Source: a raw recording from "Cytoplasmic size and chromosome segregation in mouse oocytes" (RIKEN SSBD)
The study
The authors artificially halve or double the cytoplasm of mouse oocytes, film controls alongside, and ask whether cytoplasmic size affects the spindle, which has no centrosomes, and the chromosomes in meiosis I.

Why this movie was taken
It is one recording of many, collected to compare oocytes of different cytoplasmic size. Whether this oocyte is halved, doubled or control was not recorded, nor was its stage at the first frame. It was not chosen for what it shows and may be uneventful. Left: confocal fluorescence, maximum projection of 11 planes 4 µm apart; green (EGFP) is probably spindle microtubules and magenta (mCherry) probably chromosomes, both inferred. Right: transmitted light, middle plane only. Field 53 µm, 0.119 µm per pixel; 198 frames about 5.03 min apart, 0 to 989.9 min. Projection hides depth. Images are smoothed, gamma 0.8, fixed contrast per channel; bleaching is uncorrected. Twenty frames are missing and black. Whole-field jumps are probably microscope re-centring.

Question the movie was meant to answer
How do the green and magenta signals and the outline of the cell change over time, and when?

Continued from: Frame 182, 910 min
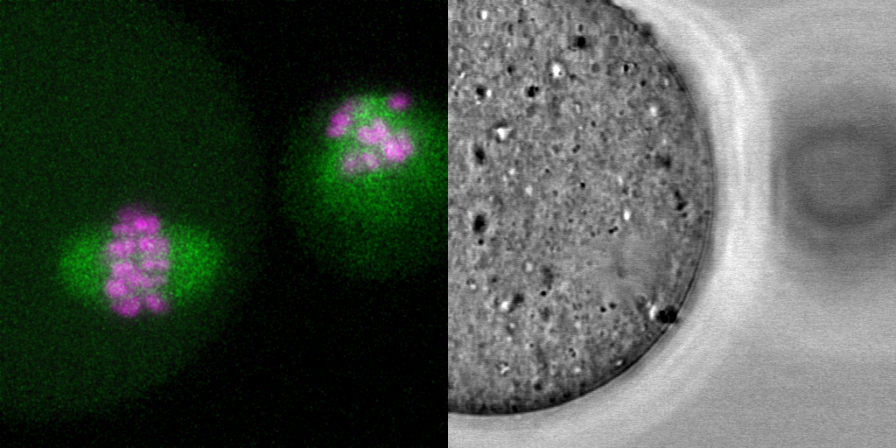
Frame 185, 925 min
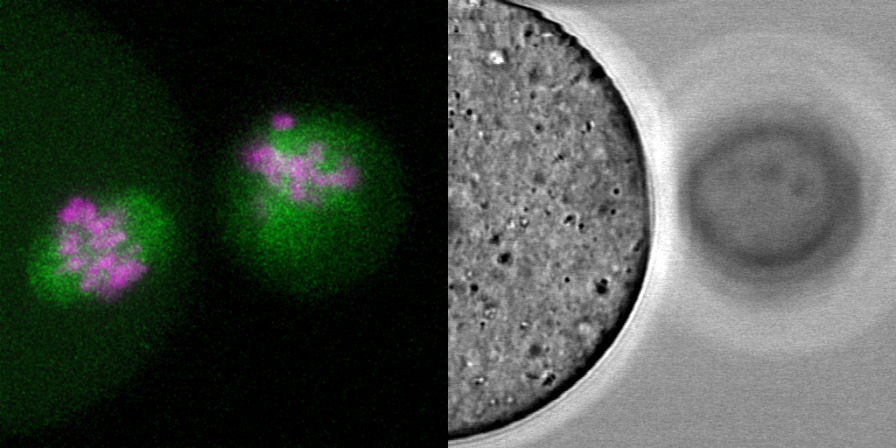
The oocyte is still holding its bipolar meiosis II spindle, now for about 250 min, and its sister chromatids have not visibly separated. The loose columns at 910 min closed into a plate about 5 µm thick by 920 min, on a spindle about 20 µm long. This supports tilt rather than early anaphase, and the broader plate at 925 min, on a spindle no longer than before, probably reflects another tilt. The axis swung about 25°, mostly by 915 min, the chromosomes moved round the oocyte toward the polar body by nearly 20°, and the granule-free patch left the middle plane, so the oocyte probably rolled. The outer pole stayed about 4 µm from the cortex in projection.

The polar body's chromosomes spread into an irregular band without a plate or nucleus. One body stays near the cell edge throughout, suggesting that it isn't simply a momentary overlap effect and may lack balanced attachment. Microtubule label remains diffuse, consistent with a poorly organized array still in an M-phase-like state.

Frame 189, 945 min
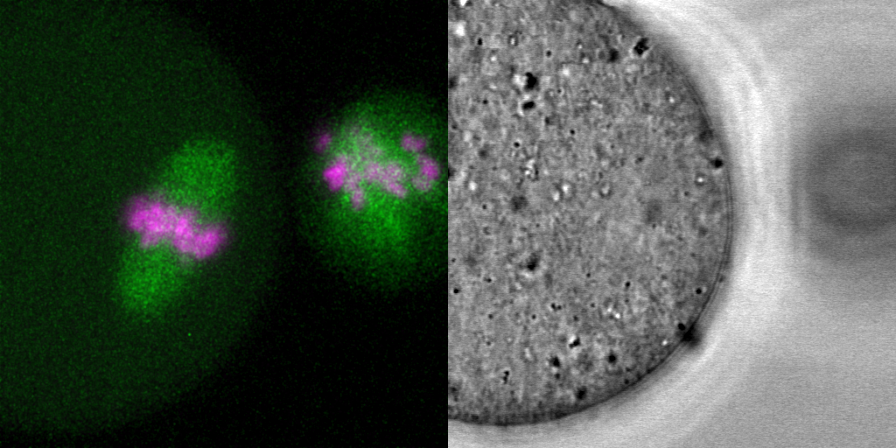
The oocyte is still holding its bipolar meiosis II spindle, now for about 270 min, and its sister chromatids remain unseparated in view. The broad chromosome band of 925-935 min closed by 940 min into a plate about 4-5 µm thick, while the spindle's apparent length rose from about 20 to 22 µm. A return to side view explains both changes and supports the tilt reading at 925 min; sisters moving apart would have widened the plate. This fits continued APC/C restraint, without proving arrest.

The axis swung a further 35° or so, in steps, so the spindle lies more obliquely along the cortex, with its nearer pole about 6 µm away. The granules seen in the middle plane changed too, which fits rolling, though a focus shift at 940 min may contribute.

The polar body's chromosomes opened into a looser arc, with bodies at both ends and no plate or nucleus. Diffuse microtubules are somewhat concentrated beside them, suggesting an array that persists without balanced attachment.

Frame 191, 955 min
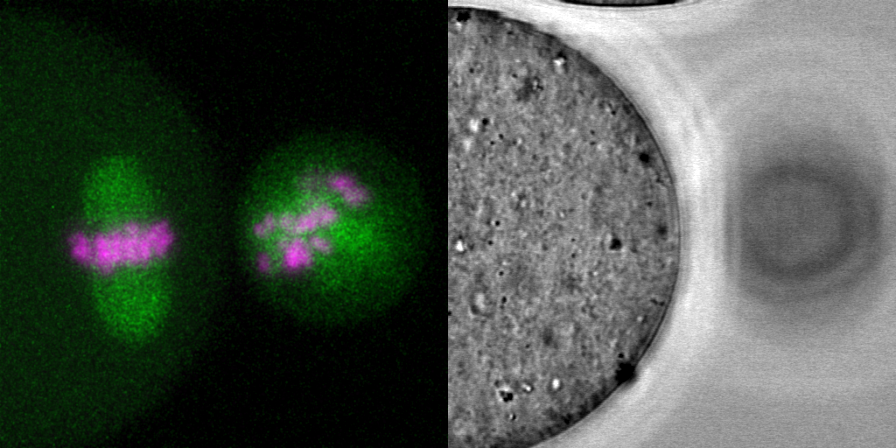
The oocyte is still holding its bipolar meiosis II spindle, now for about 280 min, with no visible sister separation. At 950 min the plate looked about 8 µm thick, with one body projecting toward a pole. By 955 min it had closed to about 4-5 µm across a spindle still about 22 µm long, which suggests a brief tilt or one weakly aligned chromosome returning rather than anaphase. This again fits restrained APC/C.

The axis swung another 30-35°, leaving the spindle nearly parallel to the nearby cortex. A granule-free patch crossed the middle plane at 950 min, so the oocyte probably rolled in depth. A dark particle at its surface barely moved along the outline, however, so if that particle is attached, the spindle may also have turned within the cytoplasm.

The polar body's chromosomes turned in the same sense into a diagonal scatter on its oocyte-facing side, with microtubules concentrated opposite. The pattern's rotation suggests rolling, and the lack of a plate still suggests unbalanced attachment.

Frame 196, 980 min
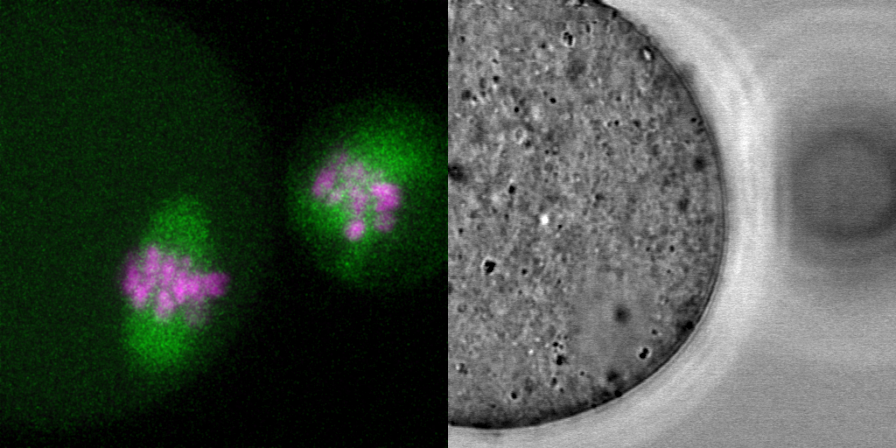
The oocyte is still holding its bipolar meiosis II spindle, now for about 305 min, with no clear sister separation. Its chromosome band broadened to about 8 µm by 970 min, tightened somewhat by 975 min, then opened to about 9 µm at 980 min as a loose cluster with one end reaching sideways. The spindle stayed about 21-23 µm long and no gap opened along its axis, so tilt or imperfect alignment explains this better than anaphase. A 980 min frame alone cannot exclude very early separation.

The spindle also moved several micrometres along the cortex, away from the polar body, and its axis swung about 20°, mostly after 975 min. A granule-free patch now matches it in the middle plane, so the oocyte probably rolled. One pole appears about 3 µm from the cortex, the other about 10 µm, so the spindle is again oblique.

The polar body's chromosomes regrouped into a loose central cluster while its densest microtubule label shifted around them, again fitting rolling. It has formed neither plate nor nucleus.

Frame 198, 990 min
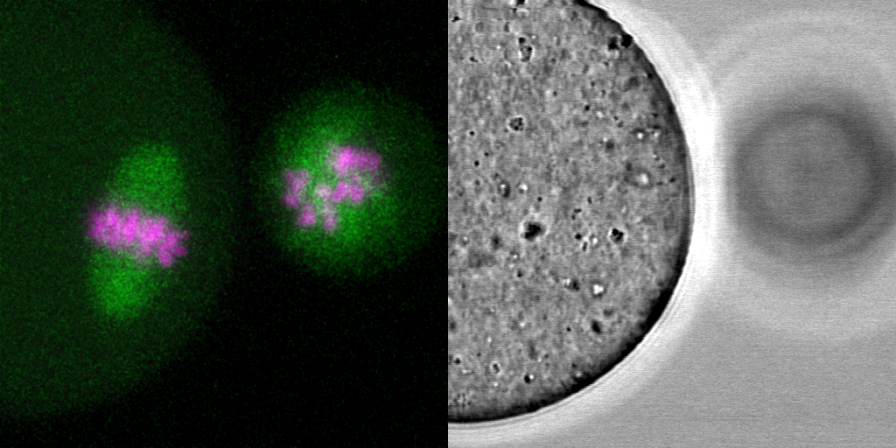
The oocyte ends the recording still holding its bipolar meiosis II spindle, about 315 min after it first looked metaphase-like. The loose cluster at 980 min tightened to about 6 µm by 985 min and to a plate about 5 µm thick by 990 min, while the spindle stayed near 20-21 µm. This argues against the very early separation I left open: parting sisters should not close up again. Tilt or brief misalignment fits better. The hold has clearly outlasted meiosis I's metaphase-like wait, so arrest with APC/C restrained is now the likeliest reading, although its molecular cause is unseen.

The spindle moved back round the oocyte toward the polar body by about 15°, mostly after 985 min, and the granule-free patch left the middle plane. This probably reflects the oocyte rolling back. Both poles now appear about 8 µm from the cortex, making the spindle nearly parallel to it.

The polar body's chromosomes spread into a loose, uneven scatter amid diffuse microtubules, so it ends without a plate or nucleus.

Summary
The oocyte completed meiosis I and stopped in a metaphase II-like state, building each spindle without centrosomes. It began in prophase I with an intact germinal vesicle, which broke down by 20 min, probably as Cdk1 rose. Microtubules gathered around the condensed chromosomes by 40-60 min, and an elongated, bipolar spindle was clear by about 191 min. Bivalents formed a plate by 291-312 min, but individual bodies still left it: one reached a pole at 312-317 min and had probably rejoined by 347 min.

Homologs were clearly separating at 497 min and reached 28-29 µm apart by 523 min, while a furrow cut off a large polar body. The midzone disappeared by 593 min. Chromosomes stayed condensed and new microtubules surrounded them in both cells, as expected when Cdk1 rebounds without nuclear reformation. The oocyte's second spindle was plainly bipolar by 673 min and kept its plate until 990 min, turning repeatedly. This fits APC/C restraint, though the movie shows no molecular cause. The polar body built an array but no lasting plate.

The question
Partly answered. The presumed microtubule signal went from diffuse (0 min) to a ball (60-126 min), barrel (191-211 min), midzone (513-523 min), then a second ball (638 min) and spindle (673-990 min). The presumed chromosome signal went from nucleolus-associated chromatin to bivalents, a plate, two sets (497-533 min) and a second plate. The outline was about 55 µm across through meiosis I, blebbed at 502-513 min and furrowed by 523 min, leaving an oocyte about 53 µm across.

Major timings are clear. The first spindle's centre came closer to the cortex in projection, from about 18 to 14 µm between 352 and 367 min, but rotation of the oocyte could contribute. Exact anaphase onset, cortical migration, alignment and abscission are uncertain because of projection, turning and cropping. One oocyte of unrecorded treatment cannot test the effect of cytoplasmic size. Its small size suggests halving, but three other oocytes of the set, also of unrecorded treatment, were only slightly larger (about 58-61 µm).

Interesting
1. The polar body assembled microtubules alongside the oocyte; its array reached about 25 µm by 638 min and 27 µm at 653-663 min before appearing shorter. Its chromosomes stayed scattered, without plate or nucleus, through 990 min. Polar bodies in two other recordings of the set also kept microtubules with scattered chromosomes, so this is not peculiar to this oocyte. Enough M-phase activity and tubulin without balanced attachment is a plausible cause. I am confident of the behaviour, not the cause. Test: compare polar bodies of different volumes with Cdk1 and kinetochore reporters.

2. The polar body was large (about 19 by 26 µm), roughly a twelfth of the oocyte's volume by a crude estimate. A spindle that shortens less than the cell does could place the furrow deeper. Moderately confident of the size, less of the explanation. Test: measure spindle length, cortical distance and polar body volume in halved, control and doubled oocytes.

3. One chromosome body travelled to a pole and probably returned to the plate within about 45 min (302-347 min), and no laggard was visible in anaphase. Correction under checkpoint delay is plausible but tentative, since anaphase came 150 min later. Test: track kinetochores in 3D, with and without Mps1 inhibition, and count chromosomes afterwards.

